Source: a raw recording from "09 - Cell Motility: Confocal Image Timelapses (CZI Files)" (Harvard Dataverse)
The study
Live cells carrying a constitutive red reporter were imaged hourly in hydrogels (3D culture inferred) under three conditions: Control, Stiff and CondMed (inferred: untreated, gel stiffening, conditioned medium). Each has three gels with three fields per gel, in four sessions. Species, cell type and gel composition are not stated.

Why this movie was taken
It is one of many recordings made to track cell motility, not chosen for what it shows. Condition Stiff, gel 2, field 2. Left (grey): red reporter, maximum projection of 27 confocal planes (nominal step 5.67 µm). Right: the same signal in red over brightfield (middle plane only), used to track gel drift. Both show one 639 µm field, 1.07 µm/pixel. Ten frames, 1 h apart, labelled hours 15-24; what hour 0 marks and the treatment timing and dose are unknown. Contrast is fixed within the movie; the brightest parts saturate. Drift in xy and focus is uncorrected: motion shared by the whole field is gel or stage drift, and cells may brighten or fade by changing depth. Objects without red may lie outside the imaged depth. Any large round outlines in brightfield are unidentified.

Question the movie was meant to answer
Do the cells move or change shape relative to the gel over these hours, and if so how?

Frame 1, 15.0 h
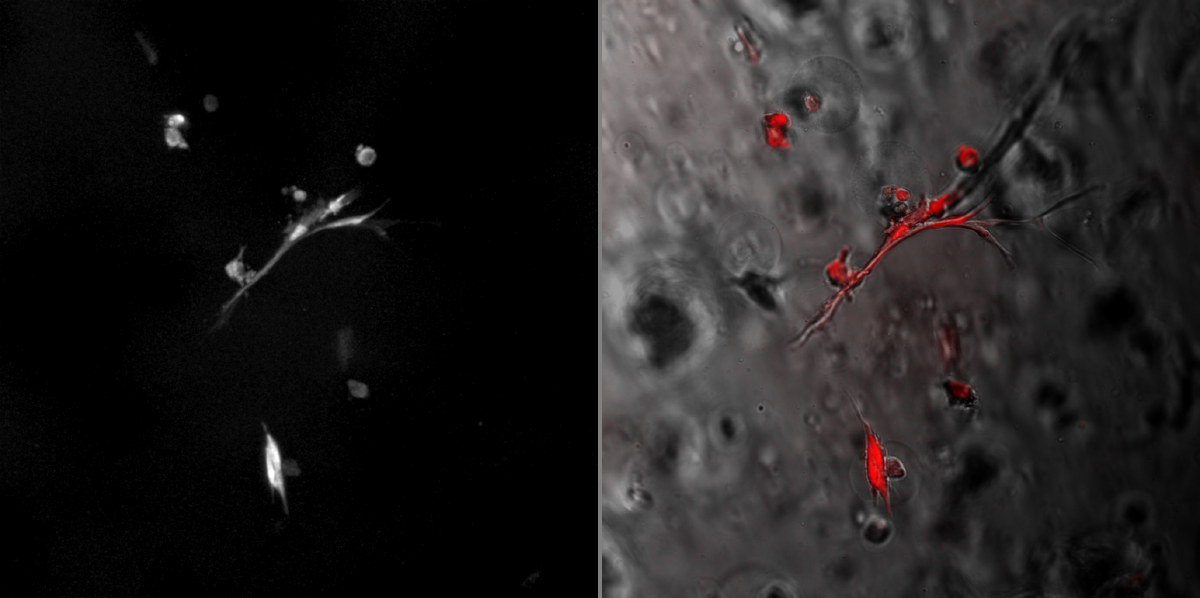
The system is a sparse population of living cells embedded in a hydrogel, probably mesenchymal or fibroblast-like judging by the spindle forms. The constitutive reporter fills the cell bodies and so reports shape rather than any signalling activity. In other 3D cultures, such cells move by extending actin-rich protrusions, gripping the matrix through integrins and pulling with actomyosin. In a tight mesh they must also cut or deform the polymer to get their bodies through. Stiffening can strengthen traction yet also confine cells, so the experiment asks which effect dominates.

At 15 h the population is mixed. One spindle cell, roughly 100 µm long with tapering ends, is clearly polarised and has already made room for itself in the gel; a dimmer, rounded cell abuts it. Above them, several cells appear to share a branched strand over 200 µm long, whose fine forked tips suggest protrusions exploring or anchoring in the gel. A dark cable continues from the strand with little reporter, and could be out-of-range cells, a fibre or a channel. Other cells are compact, about 20 µm across, and may be confined, unspread or unhealthy; the beaded cluster beside the strand could be a blebbing or dying cell. Elongation shows past spreading, but not current movement.

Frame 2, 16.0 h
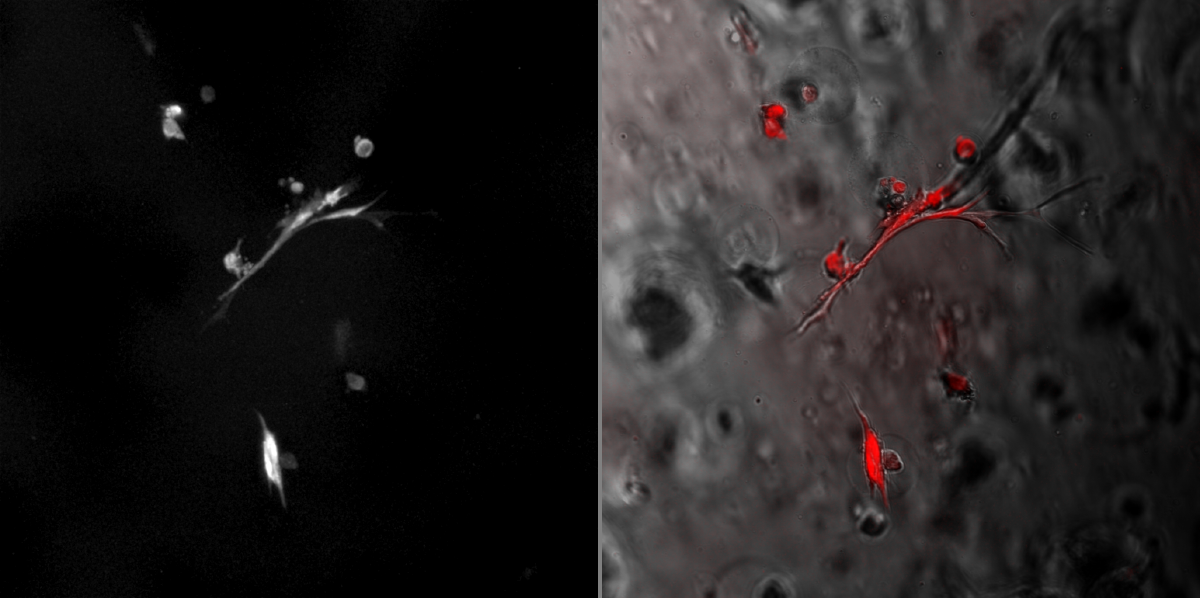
Over this hour the gel holds the cells in place, while contents shift slightly inside one of them. The compact cells, the beaded cluster and the forked far end of the strand all shift together by about 9 µm, which is gel or stage drift rather than migration.

Once that shared motion is discounted, the brightest part of the cell body within the strand sits roughly 6 µm nearer its neighbour toward the fork, and the body looks longer. This suggests the cell is moving contents along an existing track, where there is probably less matrix to clear, though overlapping cells in the projection could mimic this. At the strand's opposite end, the faint tip looks broader and less sharp without reaching further, so a slight focus change explains it as well as a spreading protrusion would. The isolated spindle's thin upper process carries more reporter, but its end in brightfield stays within about 2 µm of its earlier place and its body has not moved. So the process was already there, and extra cytoplasm or slightly brighter detection probably makes it more visible. The cells are therefore anchored or confined, with no clear new protrusion, although one interval cannot separate these.

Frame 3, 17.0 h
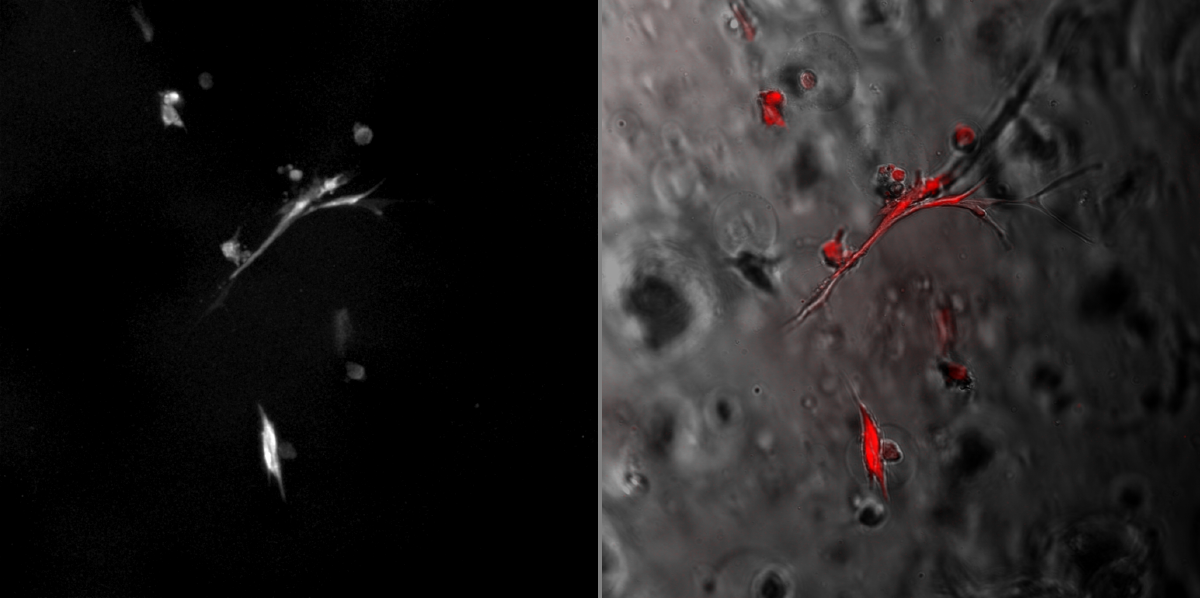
The strand's cells stay anchored this hour, including the lower-end cell, whose tip makes no clear advance. Gel specks near the process, the compact cells and the beaded cluster shift together by roughly 12 µm, so that part is drift. Against the gel, the outline of the process becomes crisper and may end a few micrometres beyond its blurred end at 16 h, but it is no further out than at 15 h. The bead beside it sharpens at the same time, so refocusing is a better explanation than actin-driven extension; the side branch probably looks longer for the same reason.

The bright body within the strand holds its place, so its earlier shift toward the fork has not continued. The spindle also keeps its position.

The main change is in the compact cells. The one above the strand loses about half its reporter in an hour and the one below the blurred elongated cell about a third, while the spindle loses only about a tenth. Two blurred, elongated cells brighten meanwhile. Opposite changes in a constitutive reporter suggest the gel is shifting in depth, so that some cells leave the imaged slab and others enter it. Cell death with leakage could also dim the compact cells. No body clearly translocates.

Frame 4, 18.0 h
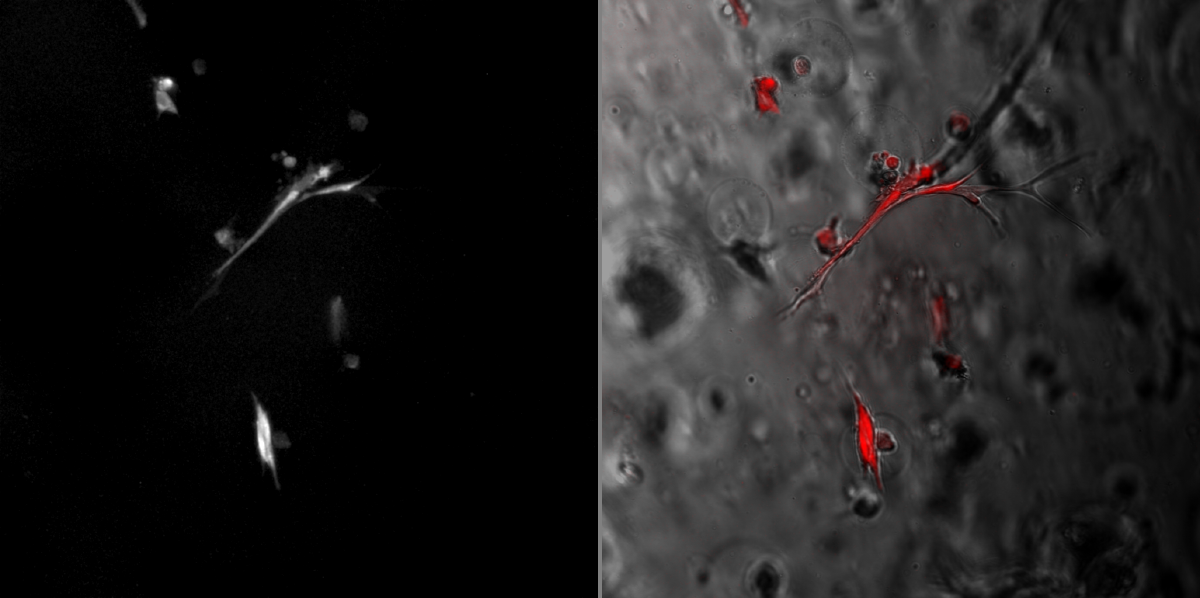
The lower-end cell still holds its process in place, while the longest branch of the far fork may be probing outward. Gel specks drift together by about 14 µm, and the lower tip follows them to within about 2 µm. The well-focused core of the process appears to reach some 5 µm closer to that tip; cytoplasm may be filling it, but the bead beside it is also changing focus, so this could be optical.

At the fork, the longest branch now ends perhaps 6 µm further out and bends at its end, as a searching protrusion might, though it is thin and could be coming into view. The reporter near the base of the fork does not concentrate: the arching arm dims no more than the spindle, while the beaded arm beside it loses about a fifth, more than the spindle's tenth.

The compact cell above the strand falls to about a seventh of its 15 h reporter, and the rounded cell beside the strand to about half. Neither outline collapses in brightfield. The blurred elongated cell brightens again, so a depth shift remains likely, although leakage from dying cells is possible. The spindle, its rounded neighbour and the beaded cluster keep their places, with no evident migration.

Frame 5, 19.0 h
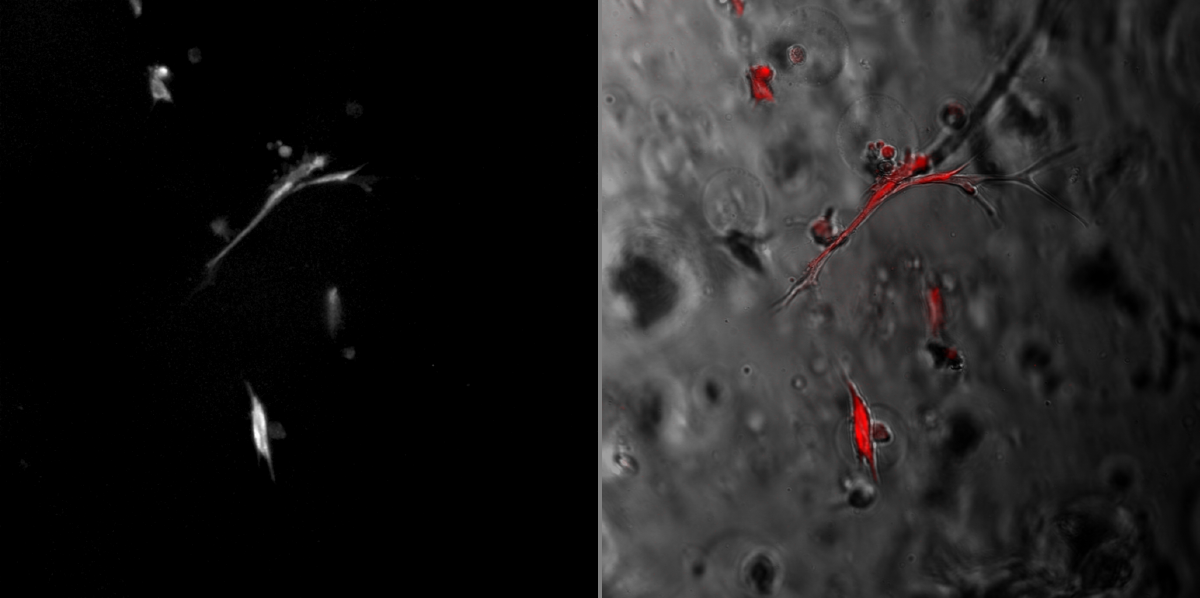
The strand's cells remain anchored, and the clearest change is the continuing loss of reporter from the rounded cell beside them. Gel specks, the spindle and its rounded neighbour shift together by about 11 µm, which is drift. Relative to the bead beside the lower process, the tip's outline gains no more than about 1-2 µm. The sharply focused core reaches some 4 µm nearer the tip, and the angle at the side branch looks more open, but the bead is still changing focus, so no new bout of extension is established.

Toward the middle of the strand, the cell body looks thicker in brightfield and the lower edge of its reporter lies perhaps 6 µm closer to the lower end, a hint that contents are shifting that way. The beaded arm near the fork fades more than the spindle does.

The rounded cell drops to about a seventh of its 15 h reporter and its remaining signal blurs. Its lateral process looks sharper, but it was already faintly present and its end has not advanced in the gel. The blurred elongated cell meanwhile sharpens at its upper end. Blurring in one cell and sharpening in another fit a shift in depth better than a change in expression, although death of the rounded cell is not excluded. No cell body clearly migrates.

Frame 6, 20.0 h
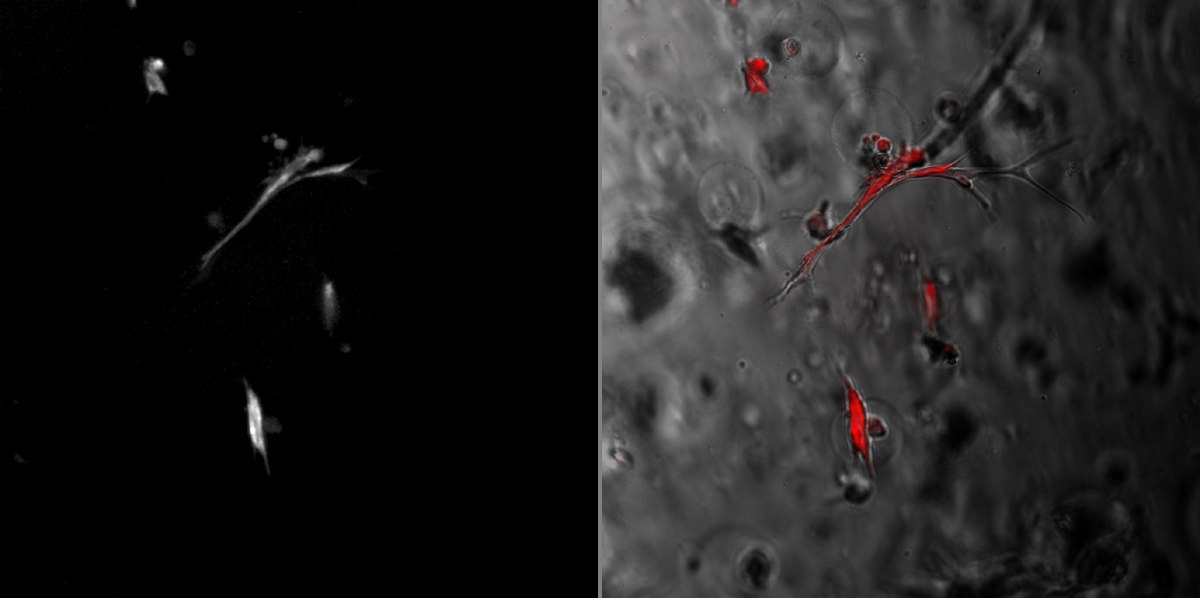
The strand's cells hold their grip through this hour, with no measurable protrusion at the lower end. Gel specks and the small bead beside the process drift together by about 8 µm, and the tip follows them to within about 1 µm. A broader sheet seems to span the angle at the side branch. Membrane or cytoplasm could be spreading there, but the region has been changing focus, so widening is uncertain.

Elsewhere, the spindle and its rounded neighbour keep their places in the gel, and the longest fork branch ends at most about 3 µm further out. The rounded cell beside the strand keeps its lateral process without growth, so that process may be anchored or stalled. Its body now retains under a tenth of the reporter it had at 15 h, and the compact cell above the strand is almost dark, yet both outlines persist in brightfield.

Most other cells also dim together, the spindle by less than a tenth. Control-gel fields dim over the same period, which points to detection rather than a shared change in expression. The blurred elongated cell brightens against that trend, probably because it is moving into the imaged depth. Protrusion still has not led to evident cell-body migration.

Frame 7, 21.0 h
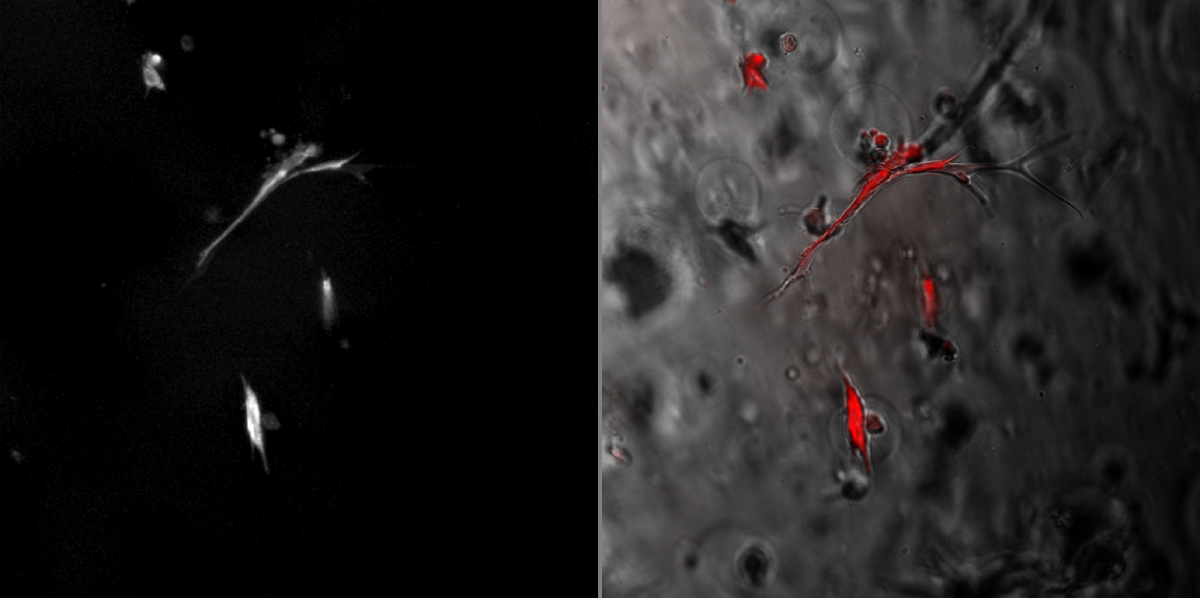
The strand's lower-end cell now probably sends out a thin filament, while reporter-filled cytoplasm spreads into the process behind it. Gel specks and the bead beside the process drift together by only about 5 µm. Against them, a faint extension appears roughly 10 µm beyond the previous end of the process, whose firm outline stays put. The bead's focus changes little this hour, which makes growth more likely than refocusing, though the filament is near the limit of detection. Actin assembly at a narrow tip could produce such a probe in an hour.

The process itself carries about twice as much reporter as before, even after allowing for the general brightening seen in the spindle. Within the strand, the cell body also brightens and the lower edge of its dense region lies about 4 µm nearer the lower end. Together these suggest cytoplasm moving toward that end, although overlap and depth could contribute.

The blurred elongated cell roughly doubles its signal and sharpens toward its upper end, as expected if it is entering the imaged depth. At the far fork the longest branch holds its length. The spindle and the rounded cell's lateral process keep their places, without evident body migration.

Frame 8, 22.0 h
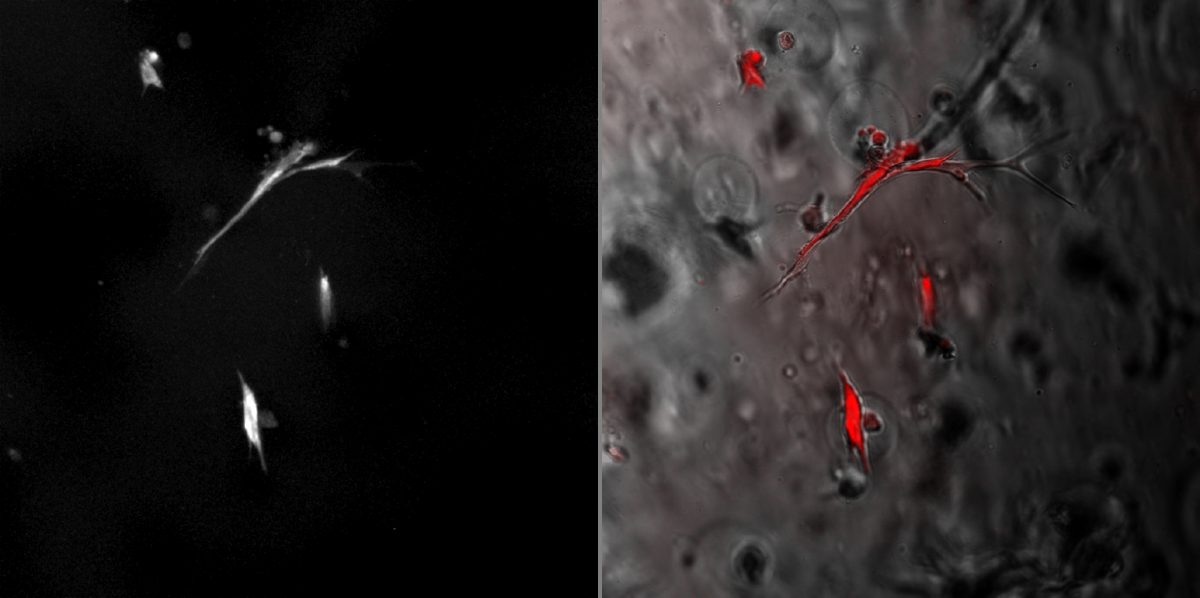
The strand now remodels at both ends: the cell body shifts reporter toward the lower end, while a branch at the far fork probably withdraws. Gel specks, the beaded cluster and the spindle's rounded neighbour drift together by only about 3-4 µm.

At the fork, the curved last stretch of the longest, reporter-poor branch disappears, so the branch ends about 11 µm nearer the strand and looks straighter, while the branch above it holds. The remaining shaft and a neighbouring round object stay sharp, so loss of focus is less likely, although brightfield shows only one plane. Adhesion failure followed by retraction, as in models of 3D protrusion (PMC6980736), would fit this loss within one hour.

Within the strand, the lower edge of the dense reporter moves about 8 µm toward the lower end, and the stretch beyond it brightens more than the spindle does. Cytoplasm is probably redistributing along the strand, though overlapping cells could change the projection. The thin filament at the lower tip persists without further measurable growth, and the process behind it looks narrower, perhaps because tension draws it taut. The compact cells and the spindle do not clearly migrate, so the cells still rearrange without leaving their places.

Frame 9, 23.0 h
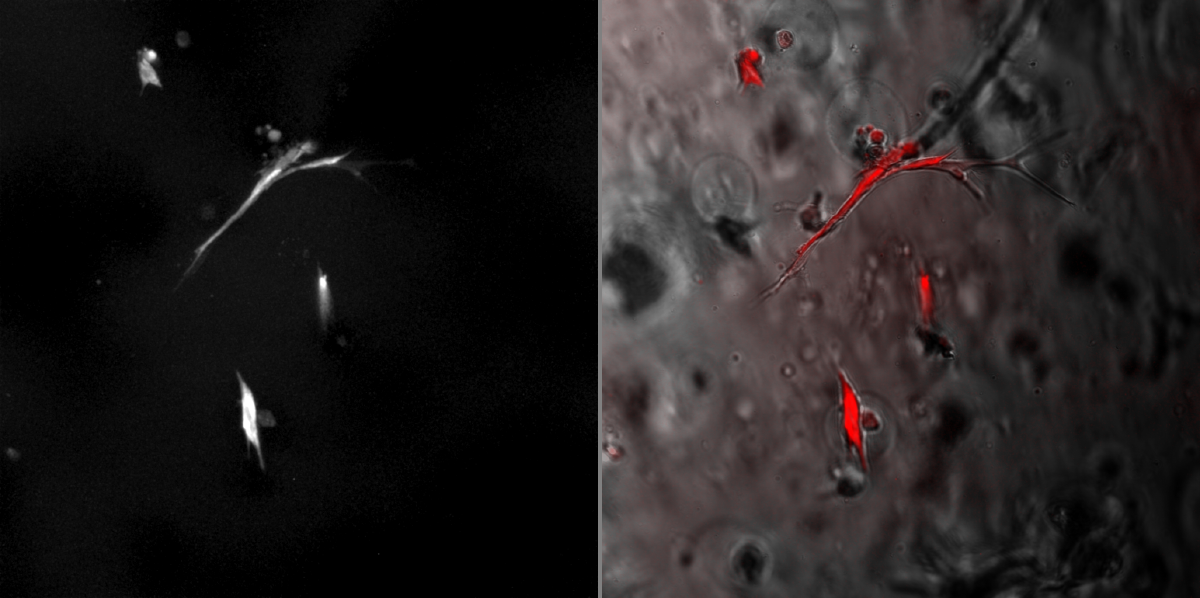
The strand's cells mostly hold their shape this hour. The gel is also nearly still: the small bead, the spindle and its rounded neighbour shift together by only about 2 µm. Against them, the firm outline of the lower-end process stays put, and the faint filament beyond it is still present, ending perhaps 4 µm further out. That is within the uncertainty of such a faint end, so it counts as neither growth nor recoil. The process is probably still anchored, since a clear loss of grip should let it shorten.

At the fork, the longest branch ends where it did last hour. Its withdrawal therefore lasted at least an hour and stopped as quickly as it began, as expected if the branch settled back to an attached point.

Within the strand, the cell body's dense reporter keeps the more extended form reached last hour, and the stretch toward the lower end brightens a little more than the spindle does. Cytoplasm has not moved back toward the fork, so last hour's shift looks more lasting than a brief fluctuation. A haze also rises across the field; control gels show it in the same hours, so it is probably a matter of detection. No cell body clearly migrates through the gel.

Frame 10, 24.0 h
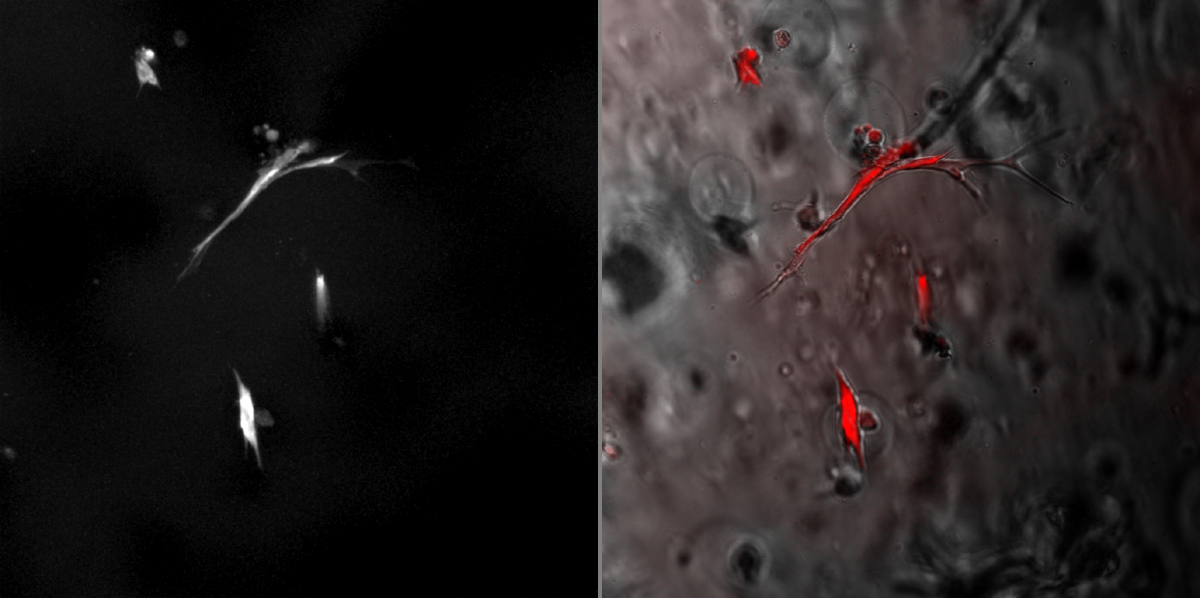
The cells are again mostly holding their shape and grip, so the quiet state seen at 23 h continues. The gel specks, the bead beside the lower-end process, the spindle and its rounded neighbour drift together by only about 2-3 µm. Against them the lower process and its filament keep their ends within about 3 µm, and the fork branches and lateral process do not change. The reporter in the strand's cell body extends perhaps another 3 µm toward the lower end, a small step in the direction it has taken since 20 h.

Across the recording, the firm outline of the lower-end process stays within about 3 µm of its 15 h place in the gel. The only probable growth is a faint filament that appears at 21 h and reaches about 10 µm beyond it. Behind it, the dense part of the cell body has extended roughly 15 µm toward that end since 20 h, and the longest fork branch lost about 11 µm at 22 h. No cell body clearly translocates. That fits cells able to remodel and shift their contents but held by adhesion or a tight mesh. Whether stiffening caused this cannot be judged from one field.

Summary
The field holds a sparse population of living cells embedded in hydrogel; the constitutive reporter shows their shape. Their bodies stay anchored or confined while contents and thin processes rearrange.

At 15 h, several elongated cells appear to share a forked strand, an isolated spindle is polarised, and other cells are compact or beaded. Until 20 h the firm outline of the strand's lower process follows the gel to within a few micrometres; apparent gains there mostly reflect changing focus. The longest fork branch may lengthen between 17 and 21 h, then loses about 11 µm by 22 h. From 21 h the lower process fills with reporter and probably carries a faint filament about 10 µm long. From 20 to 24 h the dense part of the strand's cell body extends roughly 15 µm toward that end. The spindle neither lengthens clearly nor relocates.

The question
Largely answered for this field. Relative to the gel, cells change shape modestly, at the 10 µm scale, but none clearly translocates. The spindle and the compact cells that remain visible travel with the gel while it drifts by some 50-70 µm. The cell body in the strand redistributes its contents, but its brightest point moves less than 10 µm and overlap with neighbours remains possible.

Limits are faint tips, hourly sampling, a projection that hides movement in depth, and a brightfield focus that shifts mainly between 16 and 20 h. Reporter brightness dips across the field near 20 h and haze rises from 22 h; Control gels do the same, so shared changes reflect detection. In sampled frames from two Control fields, most cell bodies also stay in place, although one Control cell contracts and rounds up between 21 and 22 h. Immobility therefore cannot be credited to stiffening without comparing all fields.

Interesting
1. The gel stretches as it drifts. Over 9 h this field lengthens by about 3.7% along one axis and under 1% across it, mostly before 20 h. Another field of the same gel lengthens by 4% on the same axis with the same slowing, and a field of the third Stiff gel by about 2% on both axes. Two Control fields and one CondMed field change by less than 1%. This points to gel-wide swelling or relaxation rather than traction by these cells. In other hydrogels, swelling is itself a mechanical stimulus, and cells elongate along its main axis (PMC9036035), so it could confound a stiffness comparison. Moderate confidence that it accompanies the Stiff condition, given so few gels. Embedded beads in gels with and without cells would test it.

2. Three compact cells lose reporter between 16 and 20 h while their brightfield outlines persist. Two, beside and above the strand, keep less than a tenth; the one below the blurred elongated cell fades less completely. A depth shift is favoured, because one blurs as it fades while the elongated cell sharpens and beads change focus. Against it, the cell beside the strand looks fairly sharp in the middle plane, where it should not leave the stack, so death with leakage remains possible. Low confidence. A viability dye and deeper stacks would decide.

3. The strand's contents shift toward its lower end as a fork branch withdraws at the opposite end. Cells could be repolarising or redistributing tension along a shared track, or acting independently. Low confidence. Membrane labels to separate the cells, faster imaging, and myosin inhibition or cutting the strand would test coupling.

